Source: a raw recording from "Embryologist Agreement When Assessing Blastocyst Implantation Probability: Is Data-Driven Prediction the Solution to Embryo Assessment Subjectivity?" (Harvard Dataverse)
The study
The deposit holds 143 transmitted-light time-lapse recordings, each of one human IVF embryo. Its spreadsheets show that embryologists and a model graded the videos for implantation probability, and that three embryologists gave Gardner scores. There are no treatment or control groups.

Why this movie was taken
It is one of the collection, not chosen for what it shows, and may be uneventful. One living embryo sits in a round culture microwell of a time-lapse incubator (EmbryoScope-type, inferred); the large bright ring is the well wall. Grey is label-free transmitted light at one focal plane; there are no fluorescent markers. 470 frames, about 15 min apart (slightly uneven), run from 0.8 h to 118.0 h on the instrument's clock (zero inferred: insemination); frame 100 = 25.5 h, 200 = 50.5 h, 300 = 75.5 h, 400 = 100.5 h. Insemination method, culture conditions, pixel size, grade and outcome are not given. Made from a compressed MP4, shrunk to 360 px, corner labels blanked, one fixed contrast, no registration. Abrupt whole-field changes of position, focus or brightness are probably from the instrument or dish handling.

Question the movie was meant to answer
How does this embryo change in form over the recording, and when, as a basis for grading it?

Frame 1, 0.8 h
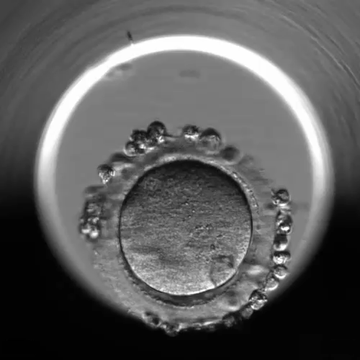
The system is a single human egg shortly after insemination, carrying the maternal mRNA, proteins and mitochondria that will run development until the embryonic genome takes over, in human embryos mainly around the 4- to 8-cell stage. Its coat, the zona pellucida, surrounds the egg as a thick ring, and rounded cumulus-corona cells, left over from the follicle, still cling outside it. In a typical fertilised egg, sperm-triggered calcium oscillations complete meiosis II, a second polar body is extruded, and two pronuclei form and then break down before the first cleavage at about a day. Cleavages without growth then lead to compaction, and a pumping outer epithelium inflates a blastocyst by about day 5. The recording tests whether, and when, this embryo reaches each step.

At 0.8 h the egg is one undivided cell with finely granular, fairly even cytoplasm and a smooth, taut membrane lying close to the zona, so the perivitelline space is narrow. No pronuclei are visible, as expected this early, so fertilisation cannot yet be judged. A small rounded outline at the egg's margin is probably the first polar body, partly overlapping the egg in projection, which would mark a mature metaphase II egg; a vacuole or a surface bulge is also possible.

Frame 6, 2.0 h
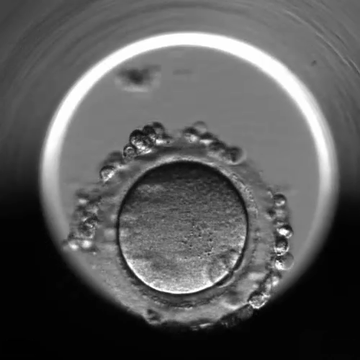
The egg is still one undivided cell, but its surface is beginning to move beside the probable first polar body. By 1.8 h the membrane there has drawn slightly away from the zona. At 2.0 h a thin crescent of perivitelline space separates them, and a second, fainter curved outline has appeared next to the first, while the rest of the egg stays smooth and round. This is the region where a mature egg's meiotic spindle usually lies, so actomyosin contraction of the cortex at the start of second polar body extrusion is a plausible cause. Slight fluid loss from the egg, or the first polar body turning into a clearer view, would look similar, and a separate new polar body is not yet resolved. No pronuclei are visible, so fertilisation is still unproven.

The cumulus-corona cells are more restless than the egg: they shift and change shape between frames, and one group gains a clear, rounded protrusion from about 1.0 h that persists. It is probably a membrane bleb, which may reflect stress or detachment of these cells and says little about the egg.

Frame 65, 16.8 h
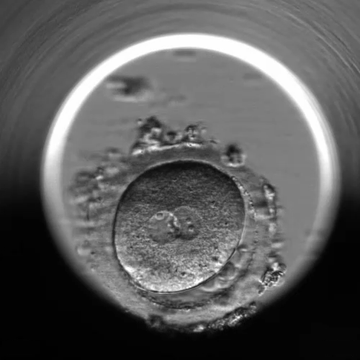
The egg has completed the visible steps of fertilisation. Beside the first rounded outline, the second one is set off by a sharp cleft at 2.3-2.8 h and is a separate rounded profile by 3.5 h. It is probably the second polar body; in ICSI zygotes its extrusion averages about 3.6-4.0 h from the start of time-lapse culture (PMC11989818). The perivitelline space there widens, and both bodies bulge into it by 5.3 h.

Two pronuclei then form, strong evidence of normal fertilisation, though a single focal plane could hide a third. One is faintly visible by 5.3-5.5 h and the other by 6.0 h. They enlarge, as nuclear import probably swells them, lie close together by 8.0 h, abut by about 10.5 h and overlap in projection by 14.0 h. In other zygotes, microtubules from the sperm centrosome and dynein draw them together.

Their nucleolar precursor bodies are scattered at 9.3 h, but by 14.3-16.8 h many line the shared border. In human and bovine zygotes this accompanies chromatin clustering near the centrosomes, which favours accurate chromosome capture. A few remain elsewhere, and both envelopes are intact, so mitosis has not begun. Some corona cells flatten along the zona, then the layer becomes ragged.

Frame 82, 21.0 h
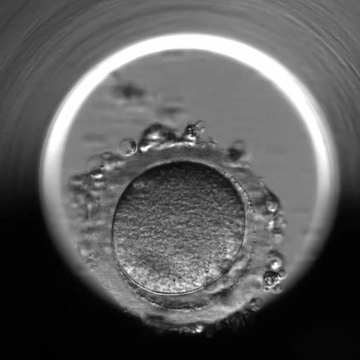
The zygote has entered its first mitosis: both pronuclei are intact through 18.8 h, still recognisable at 19.5 h and gone by 20.3 h. Just beforehand they overlap more deeply, nucleolar precursor bodies stay crowded at their shared border, and one envelope's outline becomes fainter at 19.5 h. Focus drift is an unlikely cause, because the cell edge stays sharp and the pronuclei are still absent at 21.0 h.

CDK1-cyclin B probably drives this breakdown by phosphorylating lamins and nuclear pore proteins. The precursor bodies vanish too, consistent with their disassembly as mitosis begins. The maternal and paternal chromosomes can now reach spindle microtubules, but neither chromosomes nor spindle can be resolved here.

The zygote's slightly angular outline becomes rounder by 20.3-21.0 h, probably through cortical tension changing at mitotic entry. No furrow has formed. In other human zygotes, cleavage usually follows breakdown by roughly 2-3 h, so this embryo should divide soon if its spindle assembles normally.

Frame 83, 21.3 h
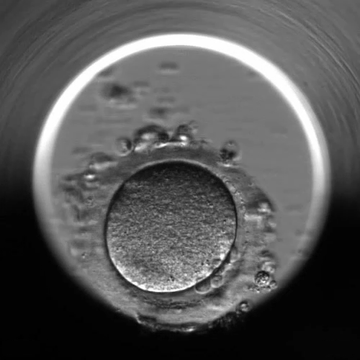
The zygote is still in its first mitosis: it remains a single round cell with a smooth edge, no furrow and no visible pronuclei. The whole well shifted and the focal plane changed between these frames, probably through dish handling, so the altered look of the corona cells and zona is not evidence of cell movement. The new plane is useful, though: the pronuclei are absent here too, which strengthens the case that their envelopes broke down rather than slipped out of focus. The spindle is probably assembling or aligning chromosomes, but it remains unresolved in the evenly granular cytoplasm.

The same plane shows at least two clear, rounded bodies in the perivitelline space against the zygote's surface, with fainter outlines beside them. They are probably the polar bodies, which often persist through cleavage, although small cytoplasmic fragments could look similar. Their sharper outlines do not mean that they have just formed.

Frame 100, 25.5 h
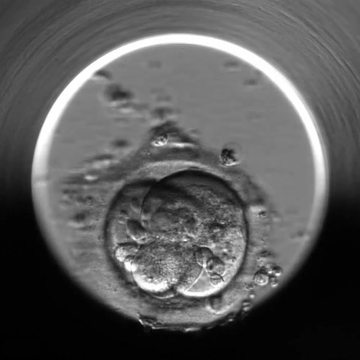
The zygote completes its first cleavage between 22.0 and 22.8 h, about 2-3 h after pronuclear breakdown, giving two similar-sized blastomeres. An actomyosin ring, positioned by the spindle, probably drove that furrow.

What follows is less orderly. By 23.3 h, granular organelles have gathered inward, first more obviously in one blastomere, leaving clear cortex. Such clearing occurs in other human early blastomeres, probably through microtubule-based transport. By 24.0 h, new membrane boundaries cross the second blastomere's clear margin, and by 24.8-25.5 h the embryo holds at least three cell-like compartments of unequal size, with small rounded bodies between them. Many of these are clear, so they are probably fragments pinched from organelle-poor cortex.

Further partition within about 2 h leaves little time for normal DNA replication. Abnormal rapid cleavage, perhaps after a multipolar first spindle, or large-scale fragmentation could explain it. In other embryos, such early cleavage is linked to chromosome errors and lower implantation. Nuclei are not clearly resolved, so the true cell count remains uncertain.

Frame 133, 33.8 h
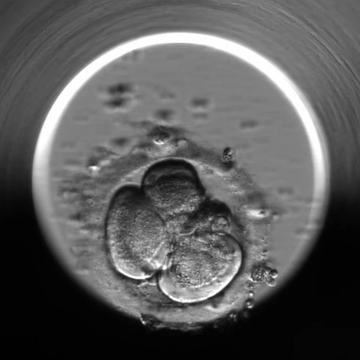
The embryo settles into a two-cell stage and then begins its second round of cleavage. The extra partitions seen at 25.5 h remain prominent at 26.8 h, but by 28.3 h two large overlapping blastomeres dominate, and from 29.8 to 32.3 h they lie side by side with smoother outlines. This weakens my earlier rapid-cleavage reading: the extra compartments were more likely transient furrows, fragments or overlapping cells. Most small bodies also become indistinct by 29.8 h; blastomeres can reabsorb fragments, but these may have moved out of focus. True re-fusion of daughter cells remains possible.

Between 32.3 and 33.8 h, one blastomere divides into at least two, while its sister appears whole. That is about 10-11 h after first cleavage, ample for DNA replication and typical of this cycle in human embryos. Granular organelles again leave clear cortex, especially in the new cells. A small dark compartment with a rounded body beside them may be fragments or another cell, so a three-way division is not excluded.

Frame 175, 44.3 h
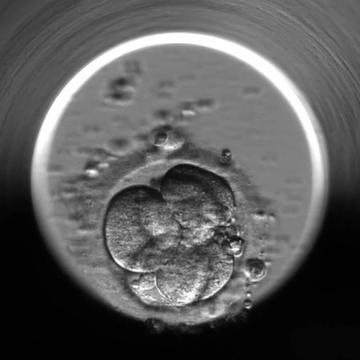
The embryo finishes its second round of cleavage and then pauses, probably in interphase. At 34.3 h a smaller rounded cell with its own clear cortex emerges between the left-hand and lower blastomeres, and by 34.5-35.5 h it overlaps the lower one, while an upper pair lies beside them. This suggests that the sister blastomere has divided too, about an hour after the first, giving about four cells. Its furrow is not resolved, and overlap leaves a fifth cell possible. Completion within a few hours of the first division at this round would be typical timing.

Clear cortex is still broad in the upper group at 35.5 h but shrinks by 37.3 h and is largely gone by 39.0 h. Organelles are probably spreading back outward as the cells leave mitosis and rebuild interphase microtubules.

From 39.0 to 44.3 h the cells stay closely packed with only small shifts and no clear new cleavage. A faint round outline in the upper group at 41.0 and 43.8 h may be an interphase nucleus. The cells are probably replicating DNA while embryonic transcription starts to build, though neither process is visible. Small rounded bodies persist at the embryo's margin, probably fragments or polar bodies, and a clear compartment beside the lower cell may be a larger fragment or part of a hidden cell.

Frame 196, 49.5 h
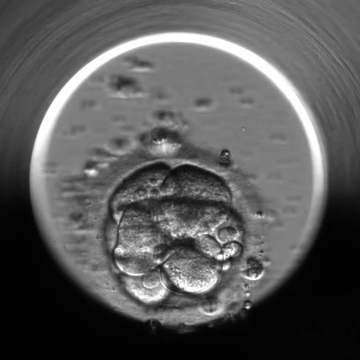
The embryo has begun its third round of cleavage, with the blastomeres dividing one after another. The left-hand cell's outer edge is slightly dented at 45.3 h, and by 45.5 h, one frame later, a furrow has split it into upper and lower cells. That is about 12 h after the second round began, enough for DNA replication and typical for human embryos. The lower cells rearrange at 46.8-47.0 h, and between 48.3 and 48.5 h new boundaries divide the large lower blastomere, followed by smaller, rounder cells by 49.5 h. Roughly six to eight cells are now present, but overlap prevents a firm count.

The daughters shift markedly and fill more of the space inside the zona. More small rounded bodies appear beside the probable polar body by 49.5 h, suggesting fresh fragmentation during these divisions. At 49.0-49.5 h a clear, organelle-poor compartment at the lower left holds one rounded body, which could be a nucleus or an inclusion. Several small circles in the upper-left cell at 49.5 h could be vacuoles, overlying fragments or multiple nuclei; one plane cannot tell. Multinucleation would suggest faulty chromosome segregation.

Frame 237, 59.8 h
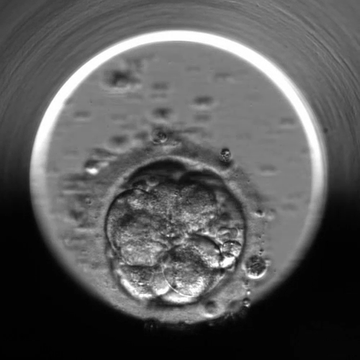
The embryo completes its third-round rearrangement, spends several hours in relative quiet, probably interphase, and then becomes active again. Its blastomeres shift and round up between 49.5 and 53.0 h, settle back into broad, closely apposed shapes by 54.8 h, and change little through 59.5 h, at roughly eight cells. Between 59.5 and 59.8 h the upper-right cell loses its broad outline, and granular lobes with new boundaries take its place, while the left-hand cell stays broad. This is about 14 h after the third round began, long enough for another cell cycle, but no furrow is resolved. Cortical contraction or cells sliding over one another would look similar.

Some boundaries also blur at 59.8 h, but many cells remain rounded, so this is not yet convincing compaction. The cluster of small bodies beside the cells persists, as expected for fragments or polar bodies. The clear lower-left compartment keeps a single rounded body throughout, so that body is a lasting structure, either a nucleus or an inclusion. The small circles in the upper-left cell shift and become fewer, which weakens, without excluding, multinucleation.

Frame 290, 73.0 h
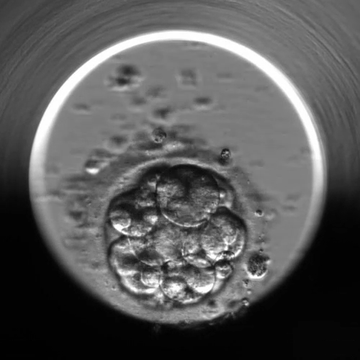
The embryo is dividing asynchronously in what is probably its fourth cleavage round, and has not yet compacted. The upper-right lobes rearrange again at 60.3-61.0 h and settle into broad cells by 61.5-62.0 h, so contraction or sliding explains them at least as well as division. The left-hand and lower blastomeres are still broad and whole at 62.5 h. By 63.0 h a new boundary divides the left-hand cell, about 17-18 h after the third round began. A right-hand cell rounds up at the same time and shows two parts by 63.3-64.8 h, and between 66.8 and 67.5 h smaller cells replace the large lower one. More rounded cells emerge by 73.0 h, giving perhaps 10-14, though overlap and fragments prevent a firm count. A large rounded cell at the top may be undivided or preparing to divide.

Internal boundaries blur at 66.3-70.8 h, perhaps through early E-cadherin adhesion or simply overlap, but sharpen again as cells round by 73.0 h. In other embryos, mitotic rounding temporarily loosens contacts this way. Clear margins and lobes at 73.0 h fit organelles withdrawing around division, although vacuoles or fragments could look similar. Small bodies persist beside the right-hand cells.

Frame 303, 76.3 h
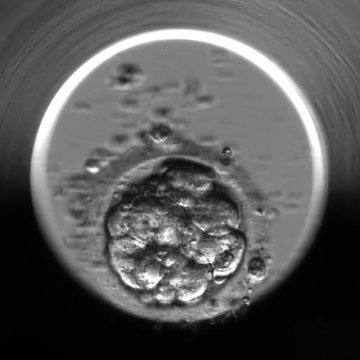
The embryo is finishing its fourth cleavage round as a late blastomere divides, while its other cells settle back into broader contact. The large, round upper cell stays whole through 74.0 h, shifts and flattens against its right-hand neighbours by 74.8 h, and is still undivided at 76.0 h. By 76.3 h two smaller cells occupy its place, so it probably divided within that quarter hour, roughly 13 h after the first cells of this round. Rotation out of the plane is a less likely alternative.

Elsewhere, the clear lobes seen at 73.0 h fill with granular cytoplasm by 74.8 h. This favours organelles spreading back after mitosis over persistent vacuoles. Broader contacts and fainter boundaries in the left and centre suggest strengthening E-cadherin adhesion and cortical tension, perhaps early compaction, but the outline is still scalloped.

Small bodies become conspicuous at the upper left from about 74.5 h, probably fragments newly formed, exposed or pushed aside by the moving cells. Fragments also persist at the lower right.

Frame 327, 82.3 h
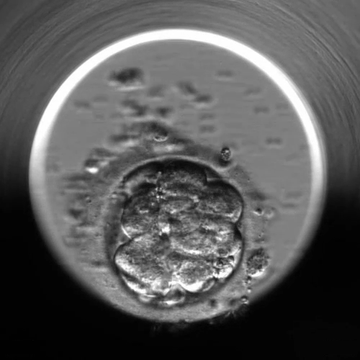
The embryo is compacting, but incompletely. Its central and left-hand boundaries are still readable at 77.3 h, fade from 78.3 h and are mostly lost by 81.3 h, while the upper and right-hand cells keep bulging outward. In other human embryos, actomyosin contractility drives compaction by tightening the cell-medium surface, with E-cadherin holding the contacts together. The cell mass also draws away from the zona on the left, widening the perivitelline space there, as pulling inward would do. This is firmer evidence than the transient blurring at 66-71 h.

By 82.3 h, several internal boundaries and a distinct left-hand lobe have returned. Some cells may be rounding for a fifth division, which would loosen contacts; a partial relaxation or slight rotation could look similar, and no furrow is resolved.

A clear, flattened compartment remains outside the mass at the upper left from about 79.3 h, and small bodies persist at the lower right and bottom. They are probably fragments left out of compaction, though the flattened one could be an excluded cell.

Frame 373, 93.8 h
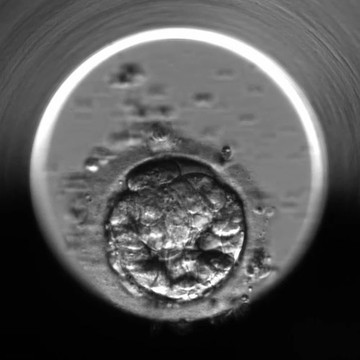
The embryo completes compaction of most of its cells, then probably starts becoming a blastocyst. Distinct lobes persist to 83.5 h. The upper-left lobe is then drawn in by 84.0-84.5 h, leaving clear, rounded bodies in the perivitelline space beside it, probably fragments shed or left out. The lower-left lobe merges last: its outline remains through 86.5 h, and the morula is smooth by 87.5-88.0 h, so the partial relaxation at 82.3 h was temporary. The mass broadens against the zona from 88.0 h. Boundaries return by 89.5-90.0 h, smooth spaces open between cells from about 92.5 h, and by 93.8 h they divide the lower half.

This fits early cavitation: outer cells, probably becoming trophectoderm, seal tight junctions and pump sodium inward, and water follows. In mouse embryos, this fluid first opens many small spaces between cells, which later merge. Vacuoles or renewed cell rounding could contribute, and no single cavity is clear yet.

The flattened body at the upper left remains outside and now looks granular and well bounded, favouring an excluded cell over a fragment. Small clear compartments ring the mass at 90.0 h, then become less distinct as it fills the zona, probably compressed or incorporated.

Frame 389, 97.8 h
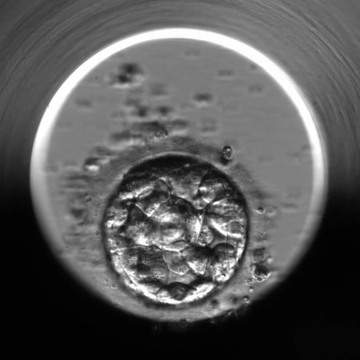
The embryo is inflating as an early blastocyst, but loses volume once along the way. From 93.8 to 95.5 h the smooth spaces in its lower half enlarge, and the mass presses against the zona. Within the next 15 min it shrinks from the zona: by 95.8-96.0 h its width has fallen by about a tenth, its cells are crowded and granular, and the spaces have mostly gone. It refills through 96.5-97.0 h and by 97.8 h is slightly larger than at 93.8 h, with broad, sharply outlined cells.

This reversible collapse strengthens the cavitation reading over vacuoles. Fluid probably leaked when a junction opened; in mouse blastocysts, rising pressure and dividing trophectoderm cells can break the seal. Actomyosin tension would then help shrink the shell. Resealing and continued sodium-driven water entry would explain recovery within about 2 h. No single cavity or inner cell mass is clear yet.

The excluded cell flattens under expansion and reappears at 95.8 h, so it was compressed, not incorporated.

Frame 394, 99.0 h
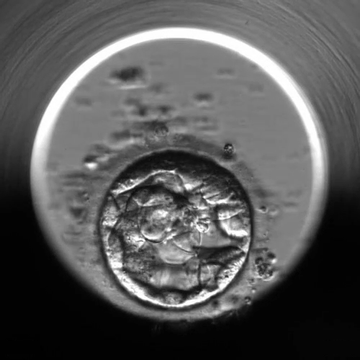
The embryo is now inflating quickly as a blastocyst, and its fluid spaces are probably merging into a larger cavity. Smooth, organelle-free spaces widen on the right and below the centre from 98.3 h, most clearly by 98.5-99.0 h, while many cells there draw back to the edge and flatten into a thin rim. The embryo's diameter grows by roughly 6-7%, or about a fifth in volume if it is spherical, and the surrounding zona widens with it. Sodium-potassium pumps and aquaporins in the trophectoderm probably supply this fluid, and the steady gain suggests that its junctions have resealed since the collapse.

A compact, granular group of cells, left of centre, separates from the opening spaces by 98.8-99.0 h. It is a candidate inner cell mass, although trophectoderm seen face-on could look similar. Stretched boundaries still cross the spaces, so some may be thin cells or bridges that have not yet let go. A small rounded body beside the group persists throughout, probably an enclosed fragment or small cell.

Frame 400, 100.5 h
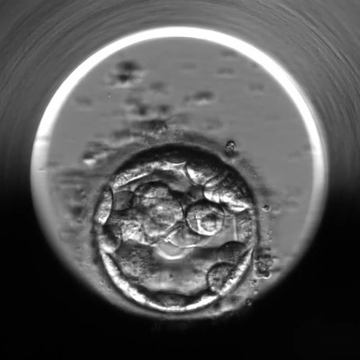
The blastocyst is still inflating, and the growing cavity is pulling its inner and outer cells apart. Its diameter gains roughly another 5%, and the zona stretches with it, so the trophectoderm is probably still sealed and pumping. From 99.3 to 99.8 h the right-hand wall cells are drawn into taut strands toward the small body beside the granular group. By 100.0 h most of these strands have gone, leaving a large rounded cell. It sits between wall and group by 100.3 h, while the wall behind it thins. Fluid pressure and cortical tension probably broke its adhesions, letting it recoil into a sphere. Its granular core and clear margin could mean mitotic rounding, vacuolation or early damage, and no division is visible.

The granular group becomes more compact and sharply bounded, strengthening the inner cell mass reading, though its fate is untested. Another cell rounds up on the lower-right rim, possibly a trophectoderm cell preparing to divide. The small enclosed body is lost from view as the strands release, so it may have been part of that junction.

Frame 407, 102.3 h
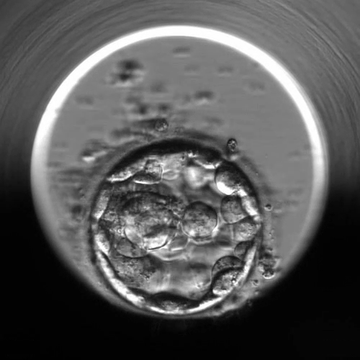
The blastocyst keeps inflating without a visible collapse, and its cavity spreads into the upper-right wall. The embryo widens by about another 6-7% and the zona stretches with it, so ion pumping probably still outpaces leakage. The thick cells packed there at 100.5 h draw apart from 101.0 h; by 101.8 h an open space separates them, leaving plump individual cells along the wall. Fluid pressure is probably breaking or stretching their contacts, though they have not yet flattened into a thin trophectoderm.

The granular group smooths into a rounded mass by 101.0-101.3 h, as adhesion and cortical tension would do, which fits an inner cell mass. The large rounded cell stays beside it, undivided, and its clear margin fills with granules by 102.3 h. This weakens both the mitotic-rounding and vacuole readings; it may join the group or remain a loose cell.

On the lower-right rim, the single round cell gives way to two overlapping profiles by 101.8 h, from division or a neighbour sliding alongside; no furrow is resolved.

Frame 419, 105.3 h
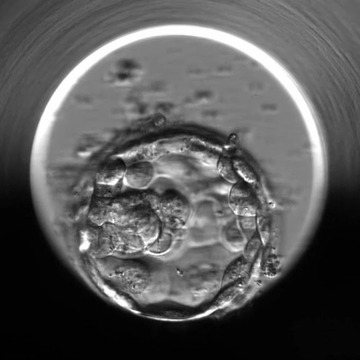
The blastocyst keeps expanding without a visible collapse, widening by roughly another 10-15% and stretching the zona with it, so the trophectoderm probably remains sealed and pumping. The lower-right wall cells lengthen along the rim by 105.3 h, while several right-hand and upper-left cells stay plump, so flattening into an epithelium is uneven.

The large rounded cell now appears to join the granular group. It touches the group by 102.8 h with its granules toward the contact and a clear margin facing the cavity; granules refill that margin by 103.8 h, and by 105.3 h the cell lies broadly against the group. Adhesion probably drives this, favouring incorporation over a loose cell, though overlap could contribute.

A thin strand crosses the cavity from about 103.5 h and at 104.5-104.8 h runs from the group's lower edge toward the opposite wall. It may be a cytoplasmic string, as seen between inner cell mass and mural trophectoderm in other blastocysts (PMC9366165), or a stretched remnant of cell contact. At 105.0-105.3 h only a granule on its line is in focus. The strand may have left the focal plane, so breakage cannot be claimed.

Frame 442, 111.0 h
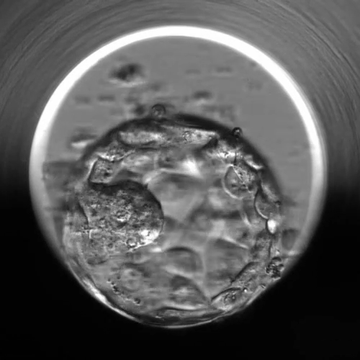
The blastocyst is now organising into a compact inner cell mass and a thinner, spread trophectoderm, but loses volume once on the way. It widens by about 11% up to 108.3 h. Within the next 15 min it shrinks by about 8% in diameter, roughly a fifth in volume if spherical, and the zona recoils part of the way with it. It regains its size by about 110 h and then holds nearly steady. Fluid probably leaked through a brief gap in the wall before resealing and pumping refilled the cavity. Many clinical studies count only larger collapses (PMC10546075).

The large rounded cell and the granular group share one outline by 106.0-107.3 h, and the group smooths into a broad, rounded mass by 110.0-111.0 h, strengthening the incorporation reading. Adhesion and cortical tension probably drive this. A bright droplet-like body appears there briefly at 106.3 h, so its identity is uncertain. A thin strand is visible at the group's lower edge from 105.5 h to about 108.8 h, then leaves view.

The rounded upper-left wall cell lengthens from 108.3 h and aligns with neighbours by 110.0 h. At 109.8 h several rounded profiles bulge briefly from the upper-right wall, perhaps dividing or blebbing trophectoderm. By 111.0 h polygonal outlines cross more of the wall, fitting an epithelium stretched by cavity pressure; some right-hand cells remain plump.

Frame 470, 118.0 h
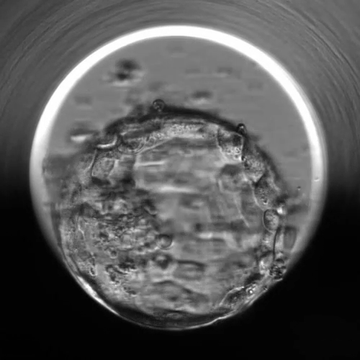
The blastocyst still expands, but slowly, widening by only about 3-5% in 7 h without another visible collapse or hatching. Its trophectoderm is probably still sealed, with fluid entry only slightly exceeding leakage or resisted by the stretched zona.

The inner cell mass changes more. It is smooth and rounded until 112.3 h, slopes and spreads along the wall by 113.3 h, then becomes blocky and, by 116.8-118.0 h, lumpy and loosely bounded, with small rounded bodies on its cavity-facing edge. Weaker cohesion, cell rearrangement or cell death could explain this. Early hypoblast sorting is possible, but untestable without markers. Rotation or focus drift may exaggerate the change, although several wall cells stay sharp.

A flattened cell on the upper-left wall rounds up by 113.5 h and shows a small bleb at 113.8 h; two rounded cells lie side by side there by 114.3-114.5 h and no longer stand out as a pair by 115.8 h. This sequence suggests a trophectoderm division followed by flattening, though no furrow is resolved. Right-hand cells remain plump, so the epithelium is still uneven as the recording ends at the expanded-blastocyst stage.

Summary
The embryo first divides without growing, then its cells adhere and an outer epithelium pumps fluid inward. A probable second polar body separates by 3.5 h. Two pronuclei appear at 5.3-6.0 h, abut by about 10.5 h and are gone by 20.3 h, as mitosis begins. The zygote cleaves at 22.5-22.8 h and, after transient extra partitioning, looks two-celled by 29.8-32.3 h. Further, asynchronous rounds begin near 33 h, at 45.5 h and around 63 h, the last ending near 76 h. Boundaries then fade, probably through E-cadherin adhesion and actomyosin tension, giving a smooth morula by about 88 h.

Fluid spaces open from about 92.5 h, probably from sodium pumping behind tight junctions. The embryo collapses at 95.5-95.8 h, recovers by 97.8 h, and its spaces probably merge from 98.5 h. A second, smaller loss, about 8% in diameter, comes at 108.3-108.5 h and is regained by about 110 h. Between 99 and 118 h its diameter still grows by about 40%, roughly threefold in volume if spherical. The zona stretches, carrying corona remnants outward. A probable inner cell mass compacts by 111 h, then loosens, beside an uneven trophectoderm.

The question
The movie answers this partly: clearly for the sequence of forms, less so for grading. Pronuclei (5.3-19.5 h), first cleavage (22.5-22.8 h), compaction (78-88 h), both volume losses and their refilling (95.5-97.8 and 108.3-110 h) and overall expansion (98.3-118.0 h) are well shown. Exact cell counts after 25.5 h are not, because cells and fragments overlap in one plane.

The embryo ends as an expanded, unhatched blastocyst. Fragments and irregular early partitions count against it, and collapse may: in pooled studies, spontaneous collapse goes with lower euploidy and ongoing pregnancy, though definitions vary and many require larger losses (PMC10546075). Two visible pronuclei, near-complete compaction and recovered expansion count for it. Its inner cell mass looked compact at 110-111 h but loose at 118.0 h, so its grade would depend on the frame chosen. Implantation cannot be judged from this recording.

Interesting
1. The embryo seems to partition soon after first cleavage (24.0-26.8 h), then looks two-celled by 29.8 h. Transient furrows, fragment reabsorption or cell re-fusion could explain this; the last might give a binucleate or tetraploid cell. Reverse cleavage was recorded in about a quarter of biopsied blastocysts, with no link to ploidy (PMC9356443). The partitions are clear, their cause is not. Multi-plane imaging with membrane and DNA labels, or single-cell genome sequencing, in donated embryos could decide.

2. A flattened body stays outside the compacted mass from about 79.3 h and reappears during the collapse at 95.8 h. It may be an excluded cell, perhaps chromosomally abnormal. Exclusion is fairly convincing; cell identity is moderate and abnormality a guess. Nuclear staining and sequencing of such bodies against the embryo would test this.

3. A large rounded cell, released as wall strands give way (100.0 h), adheres to the granular group by 105.3 h and shares its outline by 106.0-107.3 h. Cells may still be allocated during expansion. Contact is likely, true incorporation moderately so. Photolabelling such a cell, then staining NANOG, GATA6 and GATA3, would show its fate.

